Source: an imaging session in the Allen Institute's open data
# Restless synapses, a steady sum and a fading neuron in mouse visual cortex

Three synapses sit in a row on one dendrite, about 2.5 µm apart. A mouse sees the same grating more than two thousand times, and all three answer it, each at its own delay. Yet each has good and bad spells. One releases glutamate strongly for a minute, falls almost silent and then returns, and its silences are often a neighbour's best moments. Across the sampled dendrites these swings largely cancel, and the average visual input holds up for forty minutes.

The neuron receiving this input does not hold steady. Its calcium bursts become six times rarer over the same period. And its favourite stimulus, a grating that stands still, is a weak one for the average input. In this cell, the single synapse, the summed input and the output each tell a different story.

## The cell and the experiment

A neuron in primary visual cortex collects thousands of excitatory synapses from the thalamus, from its neighbours and from other cortical areas. Each releases glutamate when its axon fires, though not every time. The neuron weighs this excitation against inhibition and turns the result into spikes.

Here both ends of that process were watched in one neuron of an awake male mouse, four and a half months old. A green sensor, iGluSnFR4f, reported glutamate arriving at the dendrites. It is sensitive enough to detect single vesicles in the living brain (Nature Methods, 2025; PMC12904790). A red sensor, RCaMP3, reported calcium inside the cell. The microscope scanned two planes 24 µm apart, one through the cell body, about a hundred times a second or faster. It resolved 73 usable release sites, called synapses below. The cell is probably an upper-layer pyramidal neuron, although its type and depth are not documented. It had been imaged on an earlier day.

The mouse walked at will on a disc, its head fixed, and had no task. Gratings appeared for about 0.35 s every 0.7 s. A six-minute mixed block shuffled 14 drift directions, a still grating and a blank. Then one drifting grating, the standard, was shown 2,134 times over 27 minutes. It was interrupted by 140 deviants: a grating turned by 45° or 90°, a still grating, or an omission. The mixed block then returned, followed by rapid sequences, irregular timing, replayed motion, films and small patches for mapping receptive fields.

Percentages for glutamate and calcium are changes in fluorescence relative to rest, and ± marks a standard error. A "burst" is a calcium rise of at least 15% in the cell body, which probably reflects several spikes. Dendrites in the other plane shared 96% of these bursts, so the two planes appear to belong to one cell.

## Synapses have good and bad spells, some of them shared

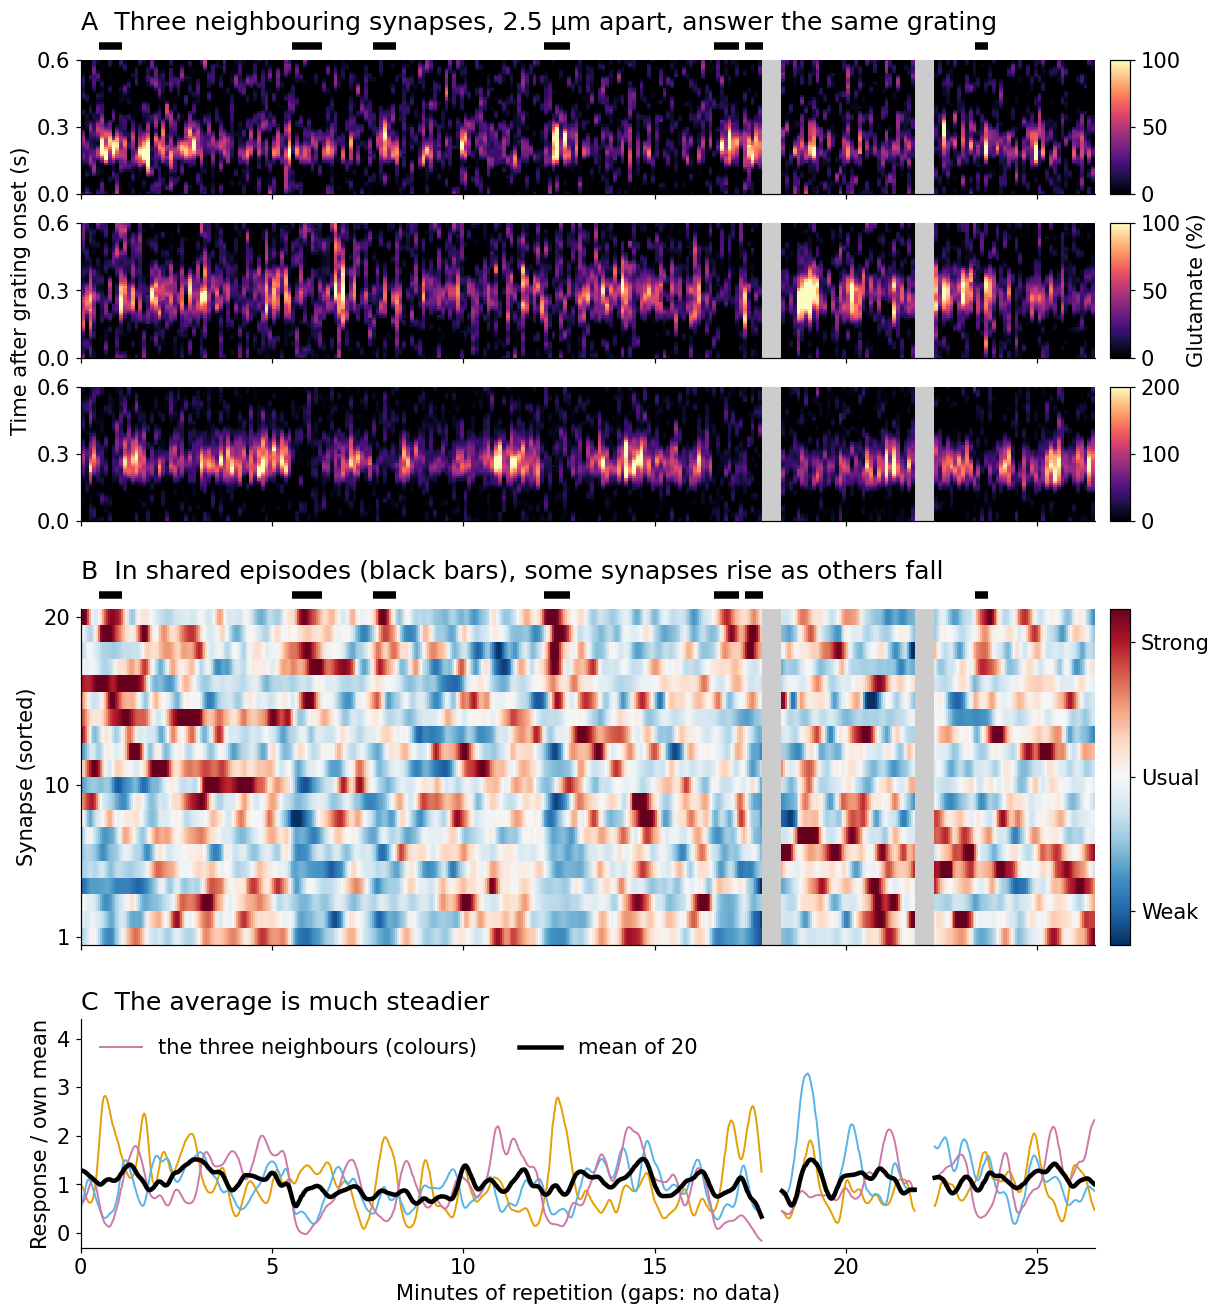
The standard drove 51 of the 73 synapses. The clearest 42 peaked anywhere from 75 to 445 ms after its onset, so a single grating reached the cell as a long relay of inputs. Panel A follows the three neighbours through the whole block. Their timing stays put while their strength comes and goes.

They were not unusual. Forty of the 51 driven synapses had runs of strong and weak responses beyond what shuffled trials produce. Among the 20 most reliable, the typical synapse responded 2.7 times more strongly in its best quarter of the block than in its worst. That ratio comes from trials not used to pick the quarters. A spell faded with a time constant of about 27 s (95% range, 18 to 54 s), or roughly forty gratings.

Over 21-second stretches, alternate trials from the same synapse rose and fell together with a median correlation of 0.44. Different synapses correlated at 0.04, and pairs within 10 µm were no more alike. But that near-zero value hides a see-saw (panel B). Several times, for 20 to 50 s, synapses in both planes changed together: nine of the 20 weakened while five strengthened. One of the three neighbours fell to about a quarter of its usual response while another doubled. This shared pattern carried about a third of the slow variation, twice the share expected by chance.

Opposed and unrelated swings both cancel in the sum. A typical synapse swung by 53% of its mean response, but the average of the 20 swung by only 21% (panel C). Complete independence would have given 14%.

Walking speed, tissue position and red-sensor brightness predicted none of the typical synapse's swings. At the five most reliable synapses, resting brightness differed by no more than 10% between good and bad spells, which argues against a change of focus.

The shared episodes may come from the eyes, which could not be checked. A shift of gaze would move the stripes and the screen's edge across many receptive fields at once, helping some inputs and hurting others. It should also change the timing of stripe-locked responses, and one strong synapse did peak about 70 ms earlier during the episodes. A change of brain state could be responsible instead. The remaining variation may reflect drift in each presynaptic neuron's excitability or each terminal's probability of release. Whatever the cause, a minute of observation gives a poor estimate of a synapse's usual response.

## The output fades while the visual input persists

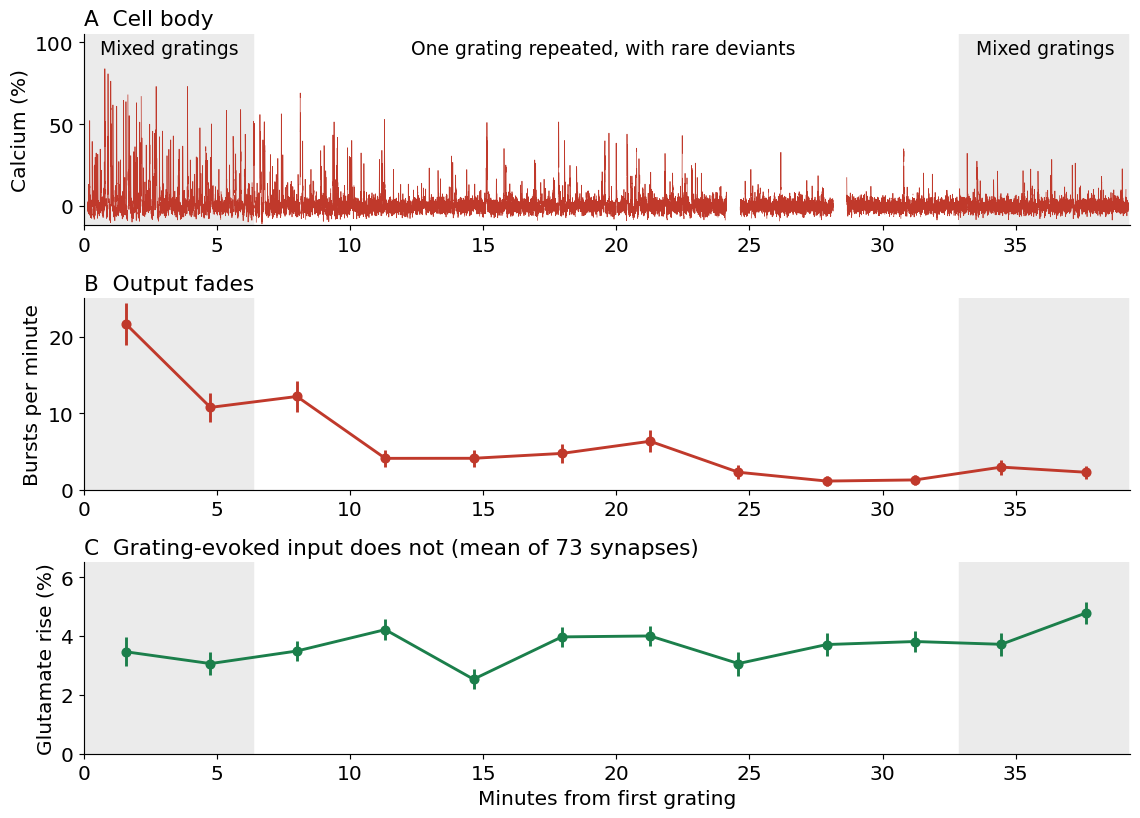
The cell body produced 16.1 bursts per minute in the first mixed block and 2.6 in the second, which contained the same set of stimuli. Looser and stricter definitions of a burst gave falls of about fourfold and more than tenfold. The decline began before the repetition did: the rate halved, from 22 to 11 per minute, between the two halves of the first block. Neither rapid sequences nor the first films restored it.

Grating-evoked glutamate did not follow. Averaged over all synapses, it was 3.3 ± 0.3% in the first mixed block and 4.3 ± 0.3% in the second. The response to the standard was 4.0% in the first fifth of its run and 3.7% in the last. Nor did the synapses seem to need rest between gratings. When the grey gap later varied from 0.15 to 1.5 s, the glutamate level reached during the grating did not depend on it.

The sampled synapses therefore did not run out of transmitter. Growing inhibition or falling excitability could quiet the cell despite steady excitation. There is a loose precedent in layer 4, where cell-body responses shrink as a grating becomes familiar over days, while the surrounding neuropil responds more strongly (Frontiers in Cellular Neuroscience, 2020; PMC6971207).

Two rival explanations remain open. The mouse may have grown less alert. It walked somewhat more in the second mixed block, but the glutamate surge at the start of walking shrank from about 9% to 3%, so some movement-related drive seems to have weakened. Prolonged illumination may also have affected the cell or its calcium sensor. Resting red brightness did not fall between the blocks, which argues against simple bleaching, but the largest transients did shrink. The calcium signal certainly faded. That spiking faded equally is unproven.

## The cell's best stimulus is a weak one for its average synapse

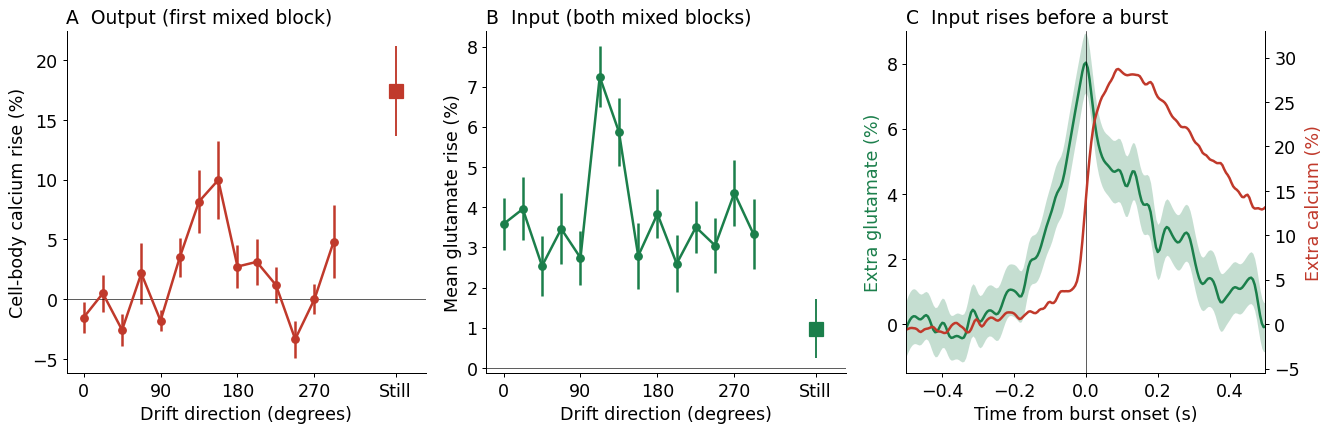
While it was still lively, the neuron was selective (panel A). Gratings drifting at 135° or 157.5° triggered a burst on 33% of trials, against 13% for other directions. The still grating, always shown in the same position, did better, with bursts on 21 of 33 trials (64%), typically after about a quarter of a second. The same stripes set in motion triggered only 2 bursts in 33 trials.

The synapses were diverse. Fifty-three of the 73 distinguished among drift directions, and every one of the 14 directions was some synapse's favourite. Their preferences partly carried over between the two mixed blocks, half an hour apart, with a median correlation of 0.50 between tuning curves. Their average was a broad pedestal with one bump (panel B): 6.6% at 112.5° and 135°, against 3.3% elsewhere. The bump overlaps the cell's preferred directions but sits one step to the side. It was clear only in the second mixed block and again in the rapid sequences, where 135° was strongest. Across all directions, input and output were only loosely related, with correlations of 0.2 to 0.4, none significant.

For the still grating they disagreed. It raised average glutamate by 1.0 ± 0.7% (about 2% after allowing for chance differences in starting level), against 3.8 ± 0.2% for drifting gratings. The gap was also there in the first block, but it opened late. During the first quarter second, as bursts were beginning, still and drifting gratings brought similar input. The cell thus burst four times as often without any extra glutamate on average. That average hid large differences: about ten synapses were driven and a few suppressed, and one rose by over 50%, about three times as much as any other.

A few powerful synapses may thus count for more than the average. Alternatively, a still pattern may recruit less inhibition than a moving one, or the decisive inputs may lie on branches that were not imaged. These 73 synapses are a tiny sample, and their brightness does not measure their electrical weight.

## Bursts follow a brief, widespread rise in glutamate

The sampled synapses did carry news of when the cell would fire. Before a burst, glutamate climbed above its level at burst-free moments with the same stimulus and similar walking (panel C above). Across about 180 bursts, the excess emerged 100 to 200 ms ahead. It averaged 3 to 4% between 150 and 30 ms before onset and peaked near 8% as calcium shot up. The lead-in alone is about as large as the entire response to an average grating.

The rise was spread thinly. Fifty-seven of the 73 synapses leaned upward before the burst, though only six did so convincingly on their own. Leakage of red light into the green signal is an unlikely cause, because glutamate was already falling when calcium peaked.

The probable mechanism is a passing surge in the surrounding network that lifts many inputs at once. On this reading, the stimulus sets the odds of a burst, and a shared fluctuation lasting a few tenths of a second helps decide the individual trial.

## Some synapses prefer an empty screen

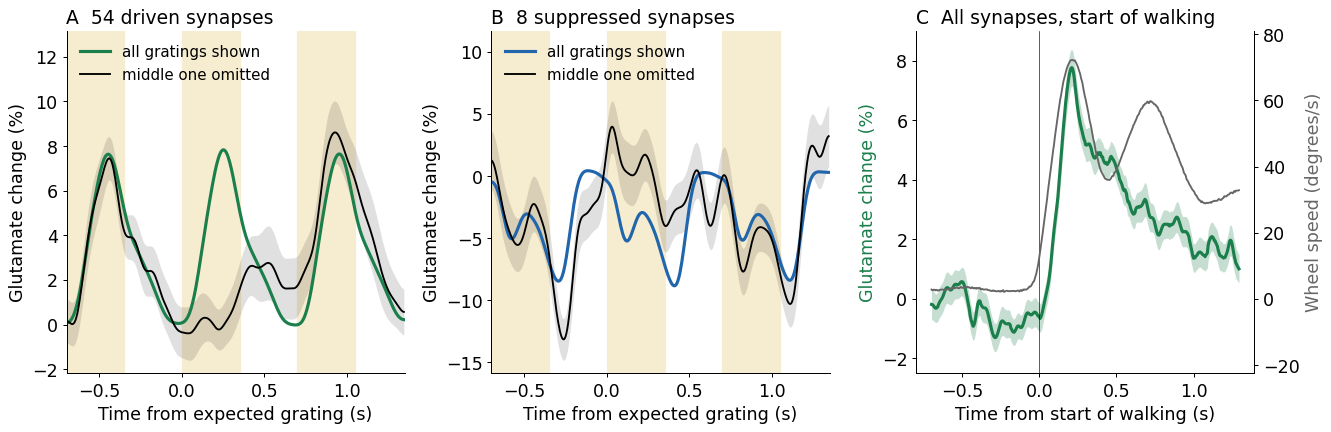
In the mixed blocks, drifting gratings drove 54 synapses and suppressed eight, or 11%. On average, the two groups kept their signs when the standard was repeated (panels A and B; tan bands mark grating times). Five of the eight were suppressed on average by all 14 directions. At the strongest, the signal fell by 30%. It was halfway down 90 ms after onset and halfway back about 200 ms after the grating ended.

At that synapse, suppression was local in visual space. Only ten synapses had a measurable receptive field. Eight excitatory fields clustered at one edge of the mapped area, 30° to 40° from its centre, and small patches in that same region shut down the most strongly suppressed synapse. The neuron thus receives both "pattern present" and "pattern absent" signals about one part of the scene, and both are excitatory. Cells suppressed by contrast are known in the mouse retina, thalamus and cortex. Any of these pathways could be the source.

The other synapses were not silent on grey either. Large glutamate transients, five times the noise, occurred about 0.20 times per second per synapse during blanks and 0.26 times during gratings. Vision added only about 30% to this ongoing traffic.

Synapses were weakly coupled from moment to moment, with mean correlations of 0.015 on grey and 0.013 around their average grating responses, values that measurement noise pulls down. Yet the pairs that were more coupled on grey were also more coupled during gratings (correlation 0.44 across pairs, below 0.06 by chance). This held for pairs in different planes too. Shared presynaptic circuits, or shared sensitivity to movement, probably link the same inputs with or without a stimulus. The grey periods were brief gaps, so they say little about prolonged rest.

## Deviant gratings may bring extra input, but omissions do not

Other work finds that visual cortical neurons respond less to a repeated stimulus and more to an unpredictable deviant, and that the enhancement needs feedback from higher areas (summarised in a 2026 preprint, PMC12803279). The average input to this cell showed no sign of the first effect and a hint of the second.

The standard evoked 3.6% when repeated and 3.6% when it was one grating among many. That equality hides some rearrangement: four synapses responded less under repetition and three more, and the average in one plane halved.

Turned gratings evoked 4.3% as deviants and 2.6% in the mixed blocks. The still deviant evoked about 5%, against 1 to 2%, and three synapses were individually enhanced. But the mouse walked nearly twice as fast during repetition, and neither difference was secure once speed was allowed for. Taken together, the deviants kept an excess of 1.5 to 2 percentage points (p = 0.02), about half a standard response. With a single block of deviants, this is only suggestive.

The cell body gave no support. It burst to still gratings on 64% of trials in the first mixed block, 17% when they were deviants and 9% afterwards. Among standards, which triggered bursts on 4% of trials, this cell would have looked like a deviance detector. Its prior liking for still gratings is explanation enough.

Omissions evoked no detectable response in the average (0.0 ± 1.0%) or at any single synapse. Driven synapses missed their usual peak, and suppressed synapses missed their dip. The latter therefore released more during an omission than during a standard, which could pass for an error signal although it requires no prediction.

The mouse may have noticed the changes. About a second after a turned deviant it slowed by roughly 28%, which it did not do after the same gratings in the mixed blocks. This was an unplanned observation and needs repeating.

## Setting off brings as much glutamate as a grating

The mouse moved about 70% of the time, in short surges. When it set off after a pause, average glutamate rose by 5.3 ± 0.5% beyond what the screen accounted for (panel C above, about 200 starts). The rise was about 9% in the first block and 3% thereafter. Thirty-eight synapses increased their release and seven reduced it. Twenty-five of the 38 were also driven by gratings, so vision and movement often shared a synapse.

The input followed the action. There was no rise in the quarter second before the wheel turned. Glutamate reached half its peak about 60 ms after wheel speed did, and peaked 210 ms after the start. In the first block, 27% of starts were followed within half a second by a burst, against 13% by chance; later only 2% were. Sustained walking did not detectably amplify the visual input, which was 3.6% during the mouse's brief pauses and 3.7% when it was moving.

The timing suggests a report of movement under way, perhaps from arousal, bodily feedback or accompanying eye movements. Steps also shake the brain, which makes this the result most exposed to artefact. The rise was similar in both planes and survived correction for measured displacement, but some contamination may remain.

## What this neuron suggests

This is one cell in one mouse, seen through a small sample of its more active synapses and with its inhibition invisible. Within those limits, it shows single inputs varying two- to threefold over tens of seconds, partly in concert, while their average response stays far steadier. That average was a poor guide to which stimulus the cell liked best and to how its responsiveness changed. A reasonable guess is that both are set by things a grating-evoked average leaves out: the weight of particular synapses, non-visual drive, inhibition and the neuron's own excitability.

